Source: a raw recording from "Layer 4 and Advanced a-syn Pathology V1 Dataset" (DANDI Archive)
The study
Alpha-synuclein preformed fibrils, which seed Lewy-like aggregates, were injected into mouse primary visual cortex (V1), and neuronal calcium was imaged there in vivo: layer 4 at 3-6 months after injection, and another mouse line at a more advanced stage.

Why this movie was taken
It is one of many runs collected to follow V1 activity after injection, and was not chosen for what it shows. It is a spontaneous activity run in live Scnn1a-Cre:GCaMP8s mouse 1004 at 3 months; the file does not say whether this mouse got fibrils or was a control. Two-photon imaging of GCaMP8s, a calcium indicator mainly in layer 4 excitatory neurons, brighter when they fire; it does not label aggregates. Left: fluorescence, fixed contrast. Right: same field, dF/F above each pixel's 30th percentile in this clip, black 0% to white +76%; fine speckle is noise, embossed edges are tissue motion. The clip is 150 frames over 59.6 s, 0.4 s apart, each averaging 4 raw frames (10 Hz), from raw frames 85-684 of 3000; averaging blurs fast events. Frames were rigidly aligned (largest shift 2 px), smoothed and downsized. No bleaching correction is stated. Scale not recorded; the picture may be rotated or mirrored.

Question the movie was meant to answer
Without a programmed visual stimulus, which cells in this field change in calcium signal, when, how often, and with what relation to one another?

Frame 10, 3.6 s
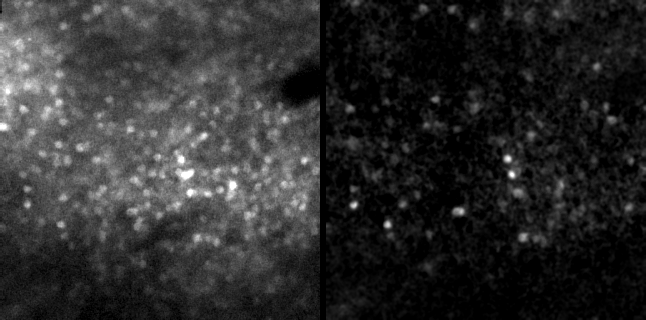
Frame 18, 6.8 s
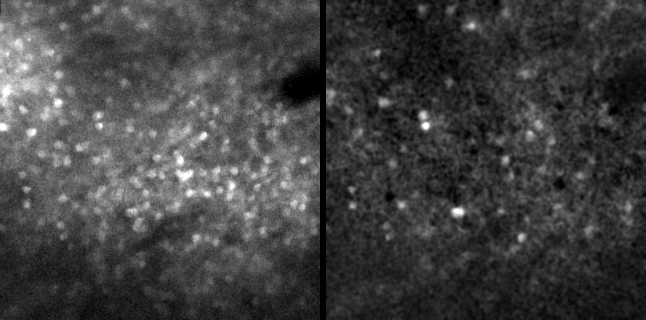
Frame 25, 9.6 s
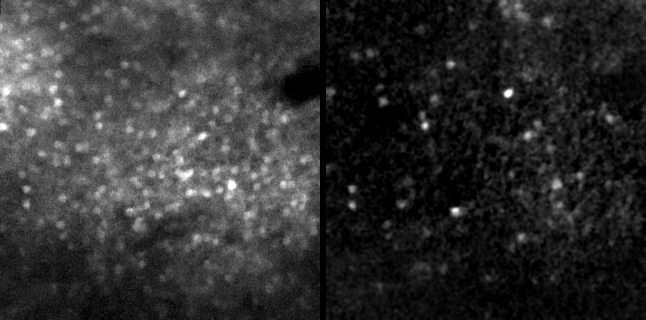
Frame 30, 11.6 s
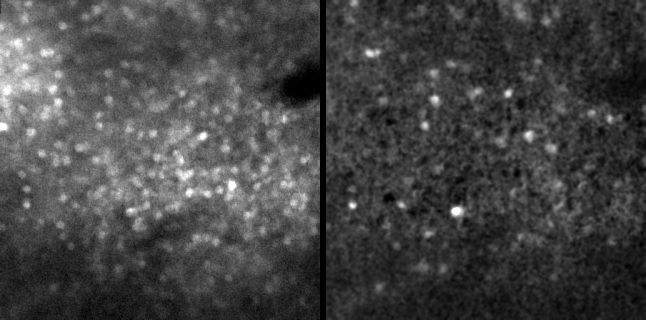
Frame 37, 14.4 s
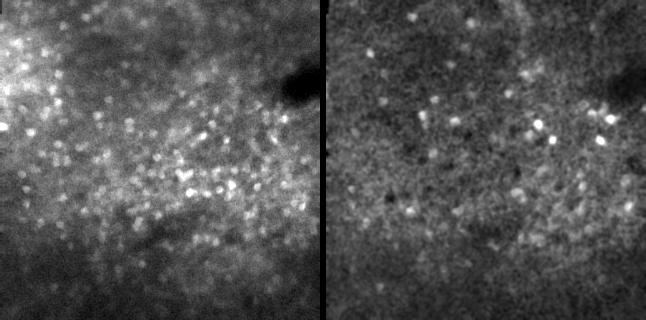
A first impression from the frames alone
The diffuse signal collapses within one 0.4 s frame, faster than active somata decay. Seen: the background haze is present at 3.2 s and gone at 3.6 s, and present at 22.0 s and gone at 22.4 s, while active somata stay distinct. My notes put typical somatic halving near 1.2 s. Inference: if the haze were neuropil GCaMP8s calcium, its fall should be limited by indicator decay and calcium clearance, so a one-frame fall weakens the neuropil explanation favoured in the summary. At 22.0 s the rise is unusually even across rich and poor tissue, as a proportional brightness change (excitation, absorption, small axial movement) would be. Brief neuropil events that decay faster than somatic spike trains remain possible.

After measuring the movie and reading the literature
Cortical background glow fades quickly; display exaggerates it
The background glow between the cells in this mouse visual cortex movie rises and falls together across the whole field and fades in about one to two seconds, at a speed the fast calcium sensor allows; the apparent single-frame blackout comes largely from the display cutting off at zero.

No calcium-insensitive channel, raw 10 Hz frames, behaviour record or injection status was available, so the cause below is inferred.

The haze between cells in this layer 4 recording is real and changes together across the field, from 0.79 to 1.21 of its mean fluorescence. The first reader was right that it falls at the three named times and that active cell bodies outlast it.

The one-frame collapse is largely made by processing. The right panel shows black below each pixel's own 30th percentile. At frames 56-57 the panel mean falls 92% while fluorescence falls 15%, and pixels below the floor go from 0% to 63% to 93% over frames 56-58. Averaging four raw frames also hides the true time course. Across 15 large falls, half is lost in 0.66 s (median) and the complete fall takes 1.6 s; 1 of 15 halves within 0.4 s. The 80 somatic events take 1.73 s to halve, which includes continued firing.

The kinetic argument against neuropil calcium fails. The sensor's paper gives a half-decay of about 200 ms in mouse brain, and half-times of 0.2-0.4 s account for every fall in this movie given a plausible resting floor. That test is permissive: it removes an objection and proves nothing more.

The reader's alternative, a proportional brightness change, matches the coarse picture (tile slope 0.99). But static fine structure scales only by half (0.53, interval 0.48-0.56), while a true gain imposed on this same movie gives 0.89-0.96. Gain plus blur does not reproduce the 6-12 px band (about 0.90-0.95 against 0.66). Pure gain is rejected in 5 of 6 movies, narrowly in one; mouse 1155 does not exclude it. A partial gain of up to roughly 40% stays possible here (inference).

Local departures from the global signal are reproducible (r=0.96), and somatic onsets are commoner when haze is high in 5 of 6 movies. Against this, onsets follow the haze rise significantly in only 1 of 6, and the static pattern weakens slightly when bright (r=-0.31), as defocus could also cause. Lateral motion does not track brightness. Published hemodynamic effects in GFP mice, about 1% at locomotion onset, are far smaller.

All five other movies show whole-field fluctuation falling faster than somata. The best reading is ordinary neuropil and out-of-focus calcium fluorescence driven by shared activity, about 70% likely. Coherent V1 neuropil is already described (PMC5519560), as is its link to population activity (PMC9950142). Nothing can be said about fibrils.

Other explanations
Whole-field laser or detector gain as sole cause: about 3% here. For: tile slopes near 1. Against: fine slope 0.53 against imposed-gain controls 0.89-0.96. In rec_16238960 gain is NOT rejected (0.80, interval 0.73-0.94, controls 0.85-0.95); in rec_16239125 only narrowly (0.60, 0.47-0.73, controls 0.75-0.89). As a part of the modulation here, up to roughly 40% cannot be excluded (inference).
Axial movement or defocus linked to brightness: about 15%. For: pattern correlation falls when bright (r=-0.31). Against: blur with gain misses the 6-12 px band (a check against); few bright fine pixels oppose the haze (1.7%, null 3.6%). Axial shift itself is untested. Lateral shift does not track brightness (r=0.18; step r=0.10; at most 0.5 px).
Blood absorption: about 7%. PMC12119086 reports about 1% GFP population change at locomotion onset; swings here are 25-30% within 1-1.2 s, and absorption should act as a gain at this scale (inference).
Wrong dark level: about 2%. Gain would need an offset near mean F (178); tile regression implies 16.
Travelling wave: not needed. Top-to-bottom lags of about 0.1 s in 3 of 6 movies fit one 10 Hz raster scan if rows were scanned in image order; three have smaller lags and some have left-right lags up to 0.16 s, unexplained.
Fibril effect: not testable.

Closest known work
Nearest: PMC5519560 (opened): V1 neuropil patches strongly correlated over 200 um (about 0.67 awake, 0.82 anaesthetised), cells less than 0.1. Same: coherent haze, independent cells. Differs: layer 2/3, visual stimulation, OGB/GCaMP6s.
PMC9950142 (opened): two-photon field/neuropil calcium in Thy1-GCaMP6f mice correlates with LFP (field mean 0.48). Same: field-wide calcium follows shared population activity. Differs: layer 2/3 somatosensory, anaesthetised.
PMC10060165 (opened): jGCaMP8s half-decay about 200 ms in mouse brain; not a neuropil study.
PMC12119086 (opened): hemodynamic occlusion in two-photon GFP imaging, about 1% population changes; the main published non-calcium rival.
PMC8643497 (abstract only): cortical dysfunction after alpha-synuclein seeding; different injection site and question.
Left as new: only the setting (Scnn1a-Cre GCaMP8s, spontaneous) and the measured fall times, not a new kind of event.

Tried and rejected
Dark object at right as a non-calcium reference: rejected, its pixels sit on the display floor (F=52.7) and cannot change. Rise/fall asymmetry as an indicator signature: positive in this movie, pooled p=0.27, not used. Tile proportionality as proof of gain: rejected, because smooth fluorescence proportional to local expression gives it too. Onset rates on rises against falls: 0.56 against 0.06 per frame here, but no difference in 2 of 6 movies and partly circular because onsets are rises. Somatic half-fall as indicator decay: rejected, far above the published 200 ms. Blur as the sole cause of the low fine slope: tested with gain plus blur and rejected on the 6-12 px band in this movie.

